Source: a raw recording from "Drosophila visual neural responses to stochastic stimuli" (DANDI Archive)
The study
The authors altered ion channel expression in single cell types of the fly motion-detection circuit, to ask how the timing of excitatory and inhibitory inputs to the direction-selective T4 and T5 cells bears on speed tuning. CT1 is an inhibitory amacrine cell that provides input to T4.

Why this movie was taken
It is one of many recordings, here from a control female with no manipulation listed (CT1_GC6f); other files show CT1 with RNAi against the calcium channel cacophony. The optic lobe of a living fly was imaged by two-photon microscopy (930 nm) with GCaMP6f in CT1 (brighter when calcium rises). One grey fluorescence panel. The session used visual stimuli, but what was shown during this clip, and when, is not stored. The clip is an excerpt (raw frames 5069-5848 of 11577), 4 raw frames averaged per movie frame, about 0.31 s apart, 0 to 59.69 s, assuming 13 Hz (the series header says 3 Hz, taken to be an error). Frames appear already motion-corrected, which can leave black margins and jumps; 1 px smoothing, fixed contrast, no bleaching correction. Horizontal stripes or uniform flicker are probably stray stimulus light. Scale not recorded; orientation may be rotated or mirrored. No structure is labelled. The clip was not chosen for its content and may be uneventful.

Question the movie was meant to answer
Does CT1 calcium fluorescence change over time in a control fly during a visual stimulus session, and if so, where and with what time course?

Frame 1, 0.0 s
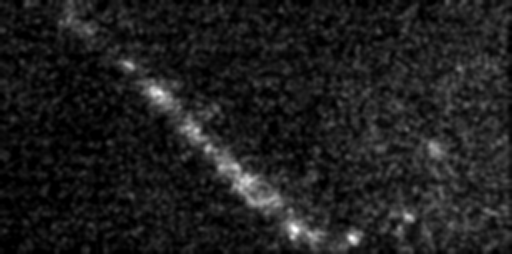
CT1 is a giant GABAergic amacrine cell. Earlier work describes one per optic lobe, sending a terminal into nearly every visual column in medulla layer M10, where T4 dendrites lie, and in lobula layer Lo1, where T5 dendrites lie. Thin neurites link these terminals, and other studies found that each behaves largely as its own electrical compartment, so one cell can supply local, column-by-column inhibition. Depolarized by its columnar inputs, a terminal should admit calcium through voltage-gated channels such as cacophony and release GABA onto the T4 or T5 dendrite, helping to set its direction and speed tuning. GCaMP6f reports that calcium, and this unmanipulated fly provides the baseline for the cacophony knockdown.

Here the CT1 terminals form one narrow, beaded layer, probably M10 cut across its columns, although Lo1 is not excluded. The beads are plausibly individual terminals or small groups. They differ in brightness, but a single frame cannot separate calcium from terminal size, indicator expression or depth of focus. A few isolated spots beyond the layer's end may be CT1 neurites or terminals in another layer; the rest of that area is near noise. Resting fluorescence is visible, but activity can be judged only if individual terminals brighten and fade over time.

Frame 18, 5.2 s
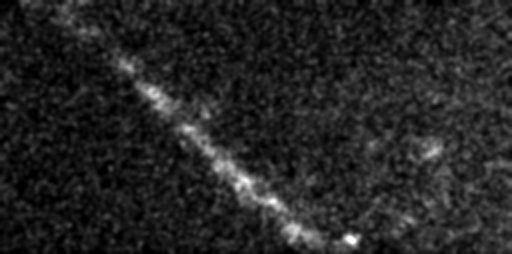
CT1 gives no rise-and-decay response over these five seconds, but its terminals do not hold quite steady. Layer fluorescence stays near its starting level until about 3 s, sinks by roughly a tenth by 4.3–4.6 s in most of the layer, most strongly at the sparse end, and is back by 5.2 s. Individual beads flicker on top of this without a consistent direction, as expected from photon noise and slight tissue movement.

A small shared calcium decrease is possible: CT1 terminals in the lobula lower their calcium to light increments as well as raising it to light decrements [PMC8371135]. The fainter distant process and the tuft beside the middle of the layer are somewhat brighter while the layer is dim, however, which suggests a small focus change.

The steady glow probably reflects resting calcium and indicator content, and small, brief signals in single terminals could be hidden in the flicker. The bright spot just past the layer's end and the fainter one farther away persist, which makes them real structures, probably CT1 processes. The tuft recurs too and may be a neurite leaving the layer.

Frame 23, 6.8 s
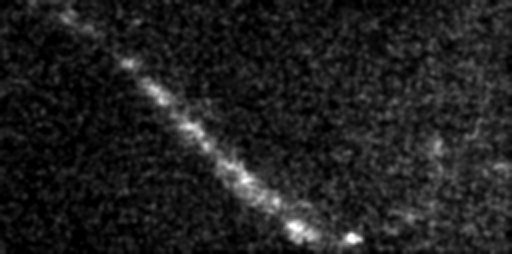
CT1's terminals brighten slightly together over these 1.6 s. Layer fluorescence climbs in small steps from 5.5 s and is about 13% above its 5.2 s level by 6.8 s, with terminal groups along the whole length contributing. The group at the end of the layer nearest the isolated bright spot shows it most strongly, but it also dips at 5.5 and 6.2 s, so its own course is dominated by flicker. The brightening does not pass in order from one column to the next, as a response to a moving edge might.

GCaMP6f could follow a rise this slow, and calcium entering many terminals at once, as under a wide-field stimulus, would fit. The rise follows a dim spell in which the distant process was brighter, though, and that process fades now as the layer gains. Tissue drifting back into the focal plane explains both changes at least as well.

The fainter distant process looks dimmer than at 5.2 s, but it is too close to background to tell falling calcium from noise or that slight focus shift.

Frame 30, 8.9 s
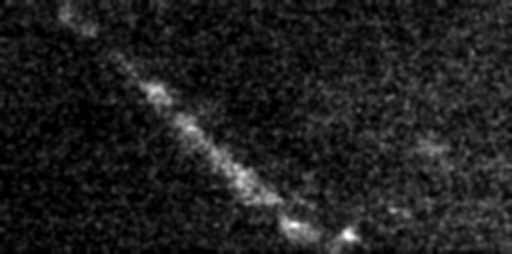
CT1's terminals peak together at 7.1 s and then dim. Layer fluorescence drops about 15% in the single frame to 7.4 s and reaches its low near 8.6–8.9 s, when the beads are also less distinct. A shared calcium rise that ends here cannot be excluded, but most of the fall is complete within 0.31 s, abrupt for GCaMP6f, which takes a few hundred milliseconds to decay by half. The isolated bright process has also shifted slightly, so tissue movement or a small focus change is the simpler explanation.

One small terminal group, in the sparse part of the layer away from the bright process, changes more than the rest. It is clear at 6.8 s, weaker by 7.4 s and faintest at 8.9 s. A column-sized calcium decline would fit CT1's known compartments, but the group is dim, so a slight focus drift is equally plausible.

The fainter distant process shows again at 7.1 and 8.0 s and, diffusely, at 8.9 s, so its earlier dimming was probably noise or focus rather than a lasting loss of calcium.

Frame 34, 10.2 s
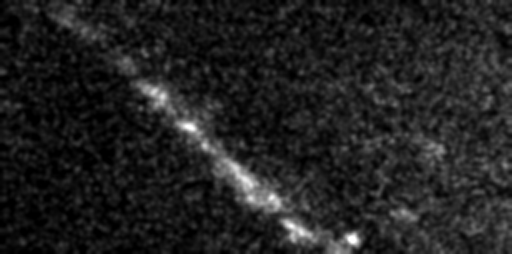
CT1's terminals brighten together again as the layer regains the sharpness it lost at 8.9 s. Layer fluorescence is about a fifth higher by 9.5–9.8 s and eases slightly by 10.2 s, and its beads are distinct again along most of their length. Beads regaining brightness and sharpness together fits tissue settling back into focus better than many terminals admitting calcium at once, although a shared calcium rise cannot be excluded.

The small terminal group in the sparse part of the layer, earlier a candidate for a local calcium fall, is visible again from 9.2 to 9.8 s and fainter at 10.2 s. That coming and going favours focus drift or noise over a sustained decline in one column.

In the broad stretch nearer the isolated bright process, the brightest points change place from frame to frame without advancing column by column. CT1's local compartments could produce such a patchwork, but none of these points shows a clear rise and decay.

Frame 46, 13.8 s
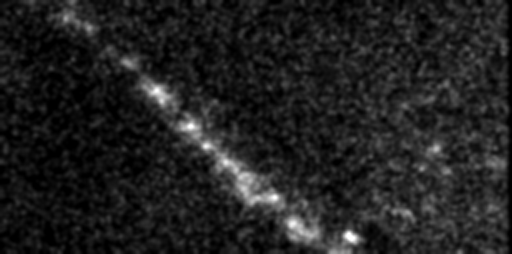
CT1 calcium stays near its resting level for another 3.6 s: the terminals hold their brightness along the layer, and no group rises and then decays. The sparse terminals at the end away from the isolated bright process are somewhat clearer at 13.8 s, including the group that had faded by 8.9 s, which further weakens the idea of a lasting calcium fall in that column. The brain appears to have shifted slightly by 13.2 s, since motion correction leaves a dark margin, so a small focus change may contribute.

The fainter distant process is the nearest thing to a transient. It is compact and brighter at 10.8 s and weaker at 11.4 s, a timescale GCaMP6f could follow. It remains visible through 13.8 s, however, with similar fluctuations in brightness and outline, so noise or movement explains this as well as a brief calcium rise. Its persistence, and that of a dimmer patch between it and the bright process, suggests real structures, possibly CT1 neurites crossing the focal plane.

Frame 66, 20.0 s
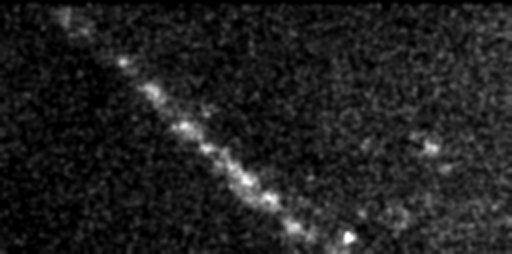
CT1 still shows no convincing calcium response over these 6.2 s: its terminals hold their level to about 17.5 s and are only slightly dimmer by 20.0 s, and no brightening spreads along the layer. The terminal group nearest the isolated bright process looks weaker at 17.8 and 19.1 s than at 14.8 s, but it is bright again at 18.8 and 19.4 s. Its flicker therefore gives no good evidence for a slow local fall in calcium, and the isolated process stays bright throughout.

The fainter distant process is mostly faint or diffuse from 14.8 to 19.1 s, then compact and clearly brighter at 20.0 s. Beads along the layer also look more distinct at 20.0 s, when a new dark margin shows that the brain has shifted. A change of focal plane therefore explains this at least as well as calcium entry into that process. A brief calcium rise there should decay smoothly over the next few frames.

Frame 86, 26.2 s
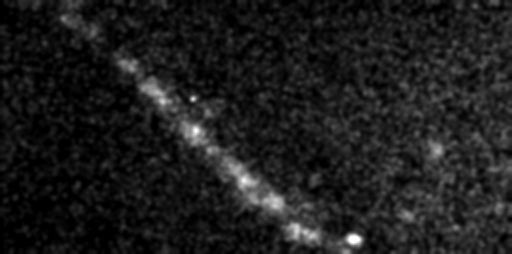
CT1's layer and its distant process change in opposite directions. The layer begins to dim at 20.3 s, reaches its low near 23.1 s, about a fifth below its 20.0 s level, and has recovered by 25.2 s. Over the same 4–5 s the distant process stays bright, on average over half again as strong as in the seconds before 20 s, and the tuft beside the layer strengthens too. The distant process dips in single frames, as at 22.2 s, but lacks the quick rise and smooth decay of a brief calcium signal.

A slow drift of the focal plane, out of the layer and into these neighbouring processes, would produce the exchange, and the bead pattern along the layer alters with it. A real fall in terminal calcium with a rise in another CT1 branch is possible, since CT1's parts can act separately, but it requires two coincident changes.

Two terminal groups that stand out in the broad stretch at 20.0 and 20.9 s blur by 22.2–23.1 s, as the same drift predicts. At 24.0 s the dimmer patch near the bright process briefly looks like a thin, bent strand, possibly a CT1 neurite in the focal plane. The pinpoint beside the layer at 26.2 s has no precursor, so it may be detector noise.

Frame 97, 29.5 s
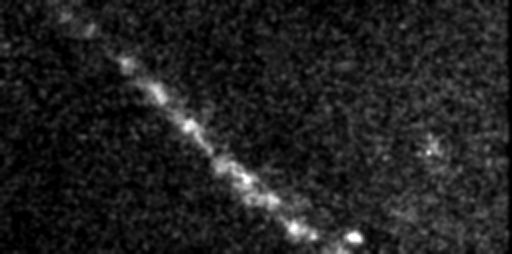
CT1 still shows no clear calcium response across the layer. The terminal group in the middle of the broad stretch has a bright core at 26.2 and 26.8 s, is more even from 27.4 to 28.3 s, and regains its core at 28.9 and 29.5 s. A small calcium rise in one or two columns could do this, but the group only returns to its earlier level, and a dark margin at 29.5 s shows that the brain has shifted again, so focus remains a likely cause. At 29.5 s a thin link joins this group to the next, possibly one of CT1's connecting neurites in the focal plane.

The distant process and the dimmer patch near the bright process keep changing shape without a smooth rise and decay. At 26.8 and 28.3 s faint signal extends from the patch toward the distant process, so they may belong to one neurite. Single pinpoints at 26.8 and 28.9 s, each in a new place, support detector noise as the source of the one at 26.2 s.

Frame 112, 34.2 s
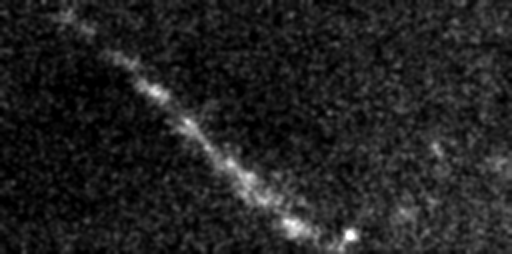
CT1 still shows no clear calcium response; its terminals lose and partly regain definition without a rise and decay. In the broad stretch, the compact cores seen at 29.5 s soften by 30.2 s and look more even at 31.1 s, when one neighbouring group has a dim centre. Some cores return at 32.0–32.6 s, blur at 33.2 s and partly re-emerge at 34.2 s. The isolated process stays bright, and the horizontally smeared terminals at 32.0 s suggest movement during scanning, so motion and focus explain this better than repeated calcium changes shared by several columns, though small ones could be hidden.

The thin link between terminals blurs and then reappears in the same place at 34.2 s, which strengthens the case for a real connecting neurite. Faint signal also runs from the isolated process toward the layer's end at 33.2–34.2 s, so that process may join the layer. The distant process is compact at 32.0 s but diffuse by 32.6 s, again with no smooth decay.

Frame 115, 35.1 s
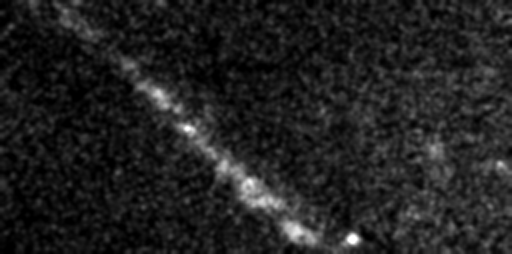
CT1 still shows no clear calcium response over this 0.9 s. In the broad stretch, the terminals are patchy at 34.5 s, more even at 34.8 s, and by 35.1 s one group has a bright rim around a dimmer centre. The group nearest the isolated process has a pinpoint core at 34.8 s that is broader again one frame later. A strong GCaMP6f signal should not rearrange this quickly without leaving a decaying tail, so noise and small focus changes remain likelier than calcium entry, though weak signals could be hidden.

The tuft beside the middle of the layer reappears at 34.5 s as a short strand angled away from a terminal, which supports its being a CT1 neurite. Signal between the isolated process and the layer's end persists through 34.8 s, then weakens at 35.1 s as the tissue shifts toward the edge of the field; this need not mean falling calcium. The distant process is compact at 34.8 s and diffuse at 35.1 s, again without a smooth decay.

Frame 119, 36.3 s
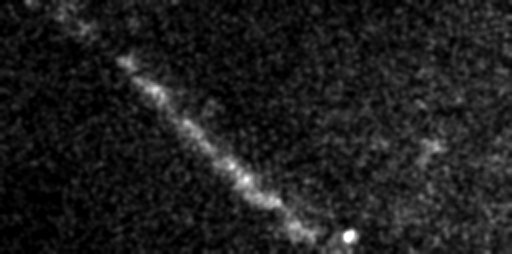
CT1 still shows no clear calcium response. One small terminal group, at the end of the broad stretch facing the gap before the last terminals, is brighter for two frames: it gains about 15% at 35.7 s, nearly keeps it at 36.0 s and is almost even with its surroundings by 36.3 s. GCaMP6f could follow a small, column-sized calcium rise on this timescale. However, the gain barely exceeds the group's usual frame-to-frame scatter, the layer looks narrower by 36.0–36.3 s and the terminals nearest the isolated process weaken at 36.3 s, so noise or a focal shift is an equally good explanation.

The bright-rimmed group has lost its rim by 35.4 s, as noise would predict. The distant process strengthens from 35.4 to 36.0 s, then spreads into a bent, possibly branched shape. That change of form suggests a CT1 neurite moving through focus more than calcium decaying in place. Signal beside the isolated process returns at 35.7–36.0 s, so its loss at 35.1 s was not lasting.

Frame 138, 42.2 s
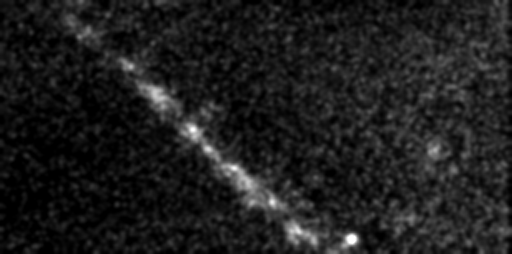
CT1 still shows no clear calcium response, and its terminals stay near their resting level through 42.2 s. The group beside the gap, noted for its short-lived brightening near 35.7 s, strengthens gradually from about 38 s, peaks at 39.1 s some 30% above its usual brightness, and loses most of that in the next frame. A small calcium rise in one column could build this way, but its end is abrupt for GCaMP6f, and other terminals gain and lose cores at unrelated times, so focus or noise remains as likely. The terminals nearest the isolated process are bright again by 37.2 s, so their weakening at 36.3 s was not a lasting fall in calcium.

The distant process goes from diffuse at 37.2 s to a thin oblique streak at 38.2 s, compact at 40.3 s, and two faint spots at 41.2 s. Calcium decaying in place should dim a fixed shape, so these changes favour a neurite drifting through focus, with noise added; the one-frame streak may be noise alone. The tuft's return at 41.2–42.2 s further supports a real CT1 branch.

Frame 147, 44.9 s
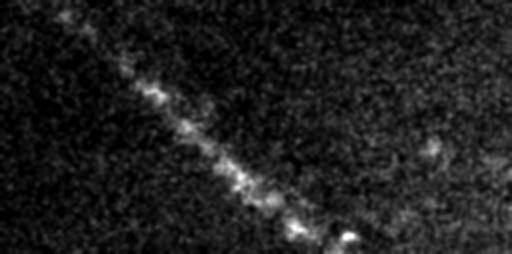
CT1's terminals dim together and partly recover. Layer fluorescence falls about a tenth between 42.5 and 42.8 s, stays low through 43.7 s and is back near its starting level by 44.9 s, with most of the layer taking part. A shared calcium decrease could do this, but the dip coincides with the largest sideways brain shift so far, and the isolated process stays bright, so movement that takes the layer partly out of focus is at least as likely.

The group nearest the isolated process dims most clearly at 42.8–43.1 s, flickers, and has a bright core from 44.0 s that is strongest at 44.9 s; no decay is visible yet. The terminal beside the tuft is also dim from 42.8 s, brightens for one frame at 44.3 s and is dim again afterwards.

Signal between the isolated process and the layer's end strengthens by 44.9 s, probably because CT1 tissue at the edge has moved into view. The isolated process is also flattened then, consistent with movement. The distant process and the patch change shape again without a smooth decay, and the tuft recurs at 44.0 s.

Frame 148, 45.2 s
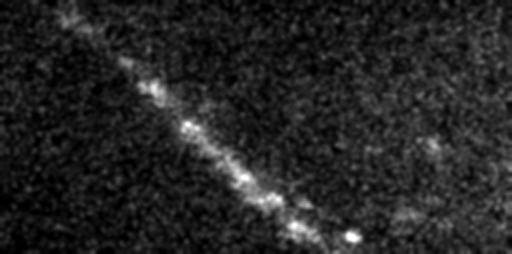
CT1's terminals brighten together in this single 0.31 s step. Layer fluorescence rises about 15%, with all parts of the layer gaining, so this is more than a change in one terminal. GCaMP6f can rise this fast, and a stimulus reaching many columns at once could produce it; a real signal should then fade over the next few frames.

The terminal group beside the tuft gains most clearly, one soft core at 44.9 s becoming two or three brighter points at 45.2 s. The isolated process brightens slightly too and is compact and round again after its flattening, so the brain moved at the same moment. A return to focus after the recent dim spell is therefore at least as likely as calcium entry.

The group nearest the isolated process keeps its core. Signal between the isolated process and the layer's end weakens, as expected if CT1 tissue at the edge is moving out of view again. A small spot beside the broad stretch sharpens where faint signal already lay, possibly a CT1 branch.

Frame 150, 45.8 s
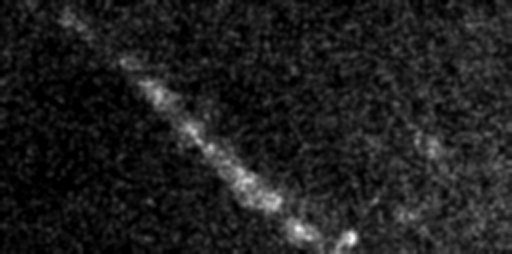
CT1's shared brightening lasts two frames and then ends. The layer is as bright at 45.5 s as at 45.2 s, then drops about 15% by 45.8 s, back to its 44.9 s level, with its beads less sharp. A brief calcium rise in many terminals would look much like this, and it is the best candidate so far for a shared CT1 response. However, the whole fall takes one 0.31 s frame, abrupt for GCaMP6f, and the isolated process changes shape at the same time, so a focus shift explains the end of it at least as well.

The group beside the tuft fades over more frames, from several bright points at 45.2 s to one core at 45.5 s and a softer, narrow streak at 45.8 s, the time course expected of calcium decaying in one column.

The isolated process is elongated at 45.5 s and hooked at 45.8 s, with a short stalk running toward the field edge near the layer's end. This strengthens the case that it is a bent CT1 neurite that may join the layer just out of view. The small spot beside the broad stretch is gone by 45.5 s, so its identity as a branch remains doubtful.

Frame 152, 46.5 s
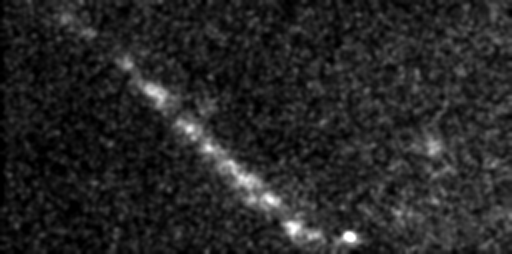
CT1 still shows no clear calcium response. Its terminals regain the sharp beading they lost at 45.8 s, first in parts of the broad stretch at 46.2 s and then along most of the layer by 46.5 s. A small calcium rise shared by many columns could brighten them together, but the layer also looks narrower and a dark margin marks another brain shift, so a return to focus is more likely. The group nearest the isolated process softens at 46.2 s and has a bright core again at 46.5 s, too brief a dip to count as a calcium fall.

The isolated process tightens from a hook into a compact, very bright spot as its stalk drops from view, as expected if a bent CT1 neurite is now cut more nearly end-on; added calcium is possible. The distant process is compact at 46.2 s and diffuse at 46.5 s, and the patch briefly forms a thin strand again at 46.2 s, which modestly supports its being a neurite.

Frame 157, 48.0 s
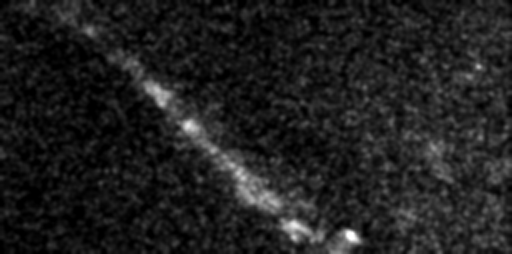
CT1 still shows no clear calcium response; its terminals stay near their earlier level and mainly lose the beading they regained at 46.5 s. In the part of the broad stretch nearer the isolated process, the last distinct core survives to 47.1 s and is gone by 47.4 s, leaving a smoother band by 48.0 s. The group beside the gap instead brightens at 47.7 s and softens one frame later, while the terminal beside the tuft keeps a core from 47.4 to 48.0 s. Calcium compartments could differ this way, but without a smooth decay a tilt or focus shift that affects parts of the layer differently is at least as likely.

The isolated process regains signal on its side facing the layer at 46.8 s, and a broader base toward the field edge by 48.0 s. This return fits the bent neurite moving back into view. The distant process is compact at 47.4 s but diffuse and elongated by 48.0 s. A distant pinpoint at 48.0 s has no precursor and is probably noise.

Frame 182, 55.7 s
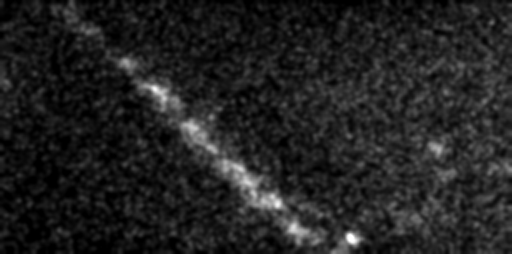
CT1's terminals hold their level to about 51.7 s, then dim together. Layer fluorescence is low from 52.6 s, reaches its minimum at 52.9–53.2 s, about 15% down, nearly recovers at 54.2 s, dips again at 54.5–54.8 s and is back by 55.1–55.7 s. Most of the layer takes part. A shared calcium decrease lasting one to two seconds is possible, since CT1 terminals can lower as well as raise their calcium with light [PMC8371135], and no brightening precedes it.

Focus is the stronger explanation for at least part of it. The distant process falls to about half its usual brightness in the first dip. From 53.5 to 54.8 s the isolated process changes from a compact spot to a bent shape with a stalk, dimming by about a fifth at 54.2–54.5 s, and signal appears between it and the layer's end. At 54.5 s the beads blur and the terminal beside the tuft fades for one frame. A bent neurite cut at another level would look like this, so the process's brightness is a poor guide to calcium.

The tuft recurs at 49.2, 51.7 and 54.5 s, supporting a real CT1 branch. The distant process otherwise alternates between compact and diffuse without a smooth decay.

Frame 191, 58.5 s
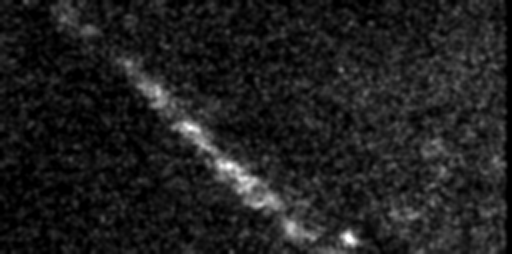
CT1's terminals brighten together for about one frame, then return to their level. At 56.6 s layer fluorescence is roughly a tenth above its neighbouring frames in every part of the layer, and by 56.9–57.5 s it has settled back. A brief shared calcium rise could do this, but the distant process strengthens in the same frame and the isolated process is compact, so a moment of sharper focus is at least as likely.

The middle group of the broad stretch then gives the most calcium-like local course in this interval: it is near its usual brightness at 57.2–57.5 s, gains about a fifth at 57.8 s and declines stepwise through 58.2 and 58.5 s. GCaMP6f would follow a small calcium rise in one or two columns this way. The gain is only about twice the group's ordinary scatter, however, the group nearest the isolated process sharpens at 57.5–57.8 s too, and a persistent dark margin from 57.2 s marks a brain shift, so focus and noise remain as likely.

The tuft recurs at 56.6 and 57.8 s, again supporting a CT1 branch. The distant process becomes faint and diffuse by 58.5 s after irregular changes, not a smooth decay.

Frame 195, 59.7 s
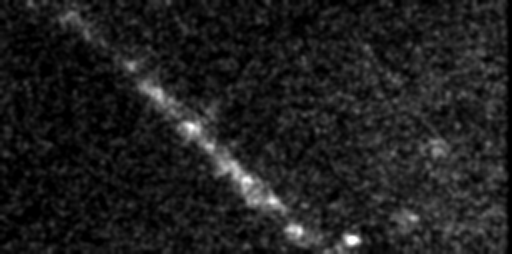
CT1 ends the clip without a clear calcium response; its terminals stay near their earlier level while their definition changes. The terminal beside the tuft keeps a bright core from 58.8 to 59.7 s, without a distinct rise and decay. The next group toward the sparse end is bright at 58.8 and 59.4 s but softer at 59.1 and 59.7 s, which looks more like noise or movement than a calcium transient. By 59.7 s the layer is narrower and the group nearest the isolated process is compact, as in earlier returns to focus.

The distant process goes from bent to a pinpoint to a rounded patch. At 59.7 s a faint oblique line seems to lead to it, possibly a CT1 neurite, though one frame cannot exclude noise. The dimmer patch gains a bright core in that last frame, so any decay is unseen.

Over the whole minute, this control CT1 did fluctuate as a layer, with dips near 4.5, 23, 43 and 53 s and short peaks near 7, 45 and 56.6 s, mostly within 10–20% of its usual level and with no lasting trend. Several of these came with movement or focus changes, so none can be assigned to calcium with confidence, and unknown stimulus timing prevents calling CT1 either responsive or unresponsive.

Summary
CT1 is a GABAergic amacrine cell. Earlier work describes a terminal in every column of medulla layer M10 and lobula layer Lo1 [PMC6338461], each acting largely as an independent unit, with ON responses in the medulla and OFF responses in the lobula [PMC7069908]. Columnar input should depolarize a terminal, admit calcium through channels such as cacophony and release GABA onto T4 or T5 dendrites.

In this control fly, the terminals formed one beaded layer, probably M10, whose resting GCaMP6f fluorescence had no lasting trend from 0 to 59.7 s. The terminals did fluctuate together, by about 6% (standard deviation). The layer dimmed by 10–20% near 4.3–4.6, 20.3–24.9, 42.8–43.7 and 52.6–54.8 s, and rose by 10–15% near 7.1, 45.2–45.5 and 56.6 s. Nothing was seen to travel from column to column. Single groups also brightened briefly, as near 39.1 and 57.8–58.5 s, close to the noise. Many of these changes came with a brain shift, a reshaped isolated process or altered sharpness, so focus explains them at least as well as calcium.

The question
The movie answers the question only partly. CT1 fluorescence did change over time, and much of the change was shared along the layer, but no change could be assigned to calcium with confidence. From 20.3 to 24.9 s the layer fell while the distant process and the tuft brightened, as expected if the focal plane drifted from one to the others. The brightening at 45.2–45.5 s is the best candidate for a shared calcium rise, but it ended within one frame as the isolated process became hooked. The dips near 43 and 53 s could be calcium decreases, but also came with movement or reshaping. Another control fly of the same dataset shows a shared rise of about a third near 52 s that lasts over a second, with some terminals gaining 60–70% in place. Responses of that size would have been visible here, whereas small or brief column-sized ones could be hidden by noise. Because stimulus times are unknown, CT1 may have been unstimulated or weakly responsive. One control clip also cannot show what cacophony knockdown does.

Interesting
1. The layer's fluctuations include a weak component with a period near 10 s (assuming 13 Hz), strongest in the broad stretch and absent from sideways movement, the distant process and the background. Three of four other recordings examined, two control and one knockdown, show a similar period in their brightest structures; in the knockdown the background shares it, perhaps as stray stimulus light. CT1 may therefore have been following a repeating stimulus cycle. This is tentative: the component is under a quarter of the variance, would not stand out in this clip alone, and includes about six cycles. Stimulus time stamps would settle it.

2. The broad stretch of terminals stays about two to three times brighter than the sparse end. This could reflect higher resting calcium, and perhaps stronger tonic GABA release, in some columns, or simply larger terminals, more indicator or better focus. I am confident of the pattern but not its cause. Co-expressing a calcium-insensitive fluorophore and imaging in depth would separate these.

3. The isolated process becomes hooked with a stalk at 45.8 s and again bends at 53.5–54.8 s. It is probably a bent CT1 neurite, perhaps joining the layer; I am moderately confident of the bend, less so of the connection. Its brightest part usually reaches the top of the display range, so calcium changes there could be missed. The tuft and the distant process recur throughout and are real structures, possibly CT1 branches linking layers. A z-stack, sparse labelling or connectome comparison could trace them.

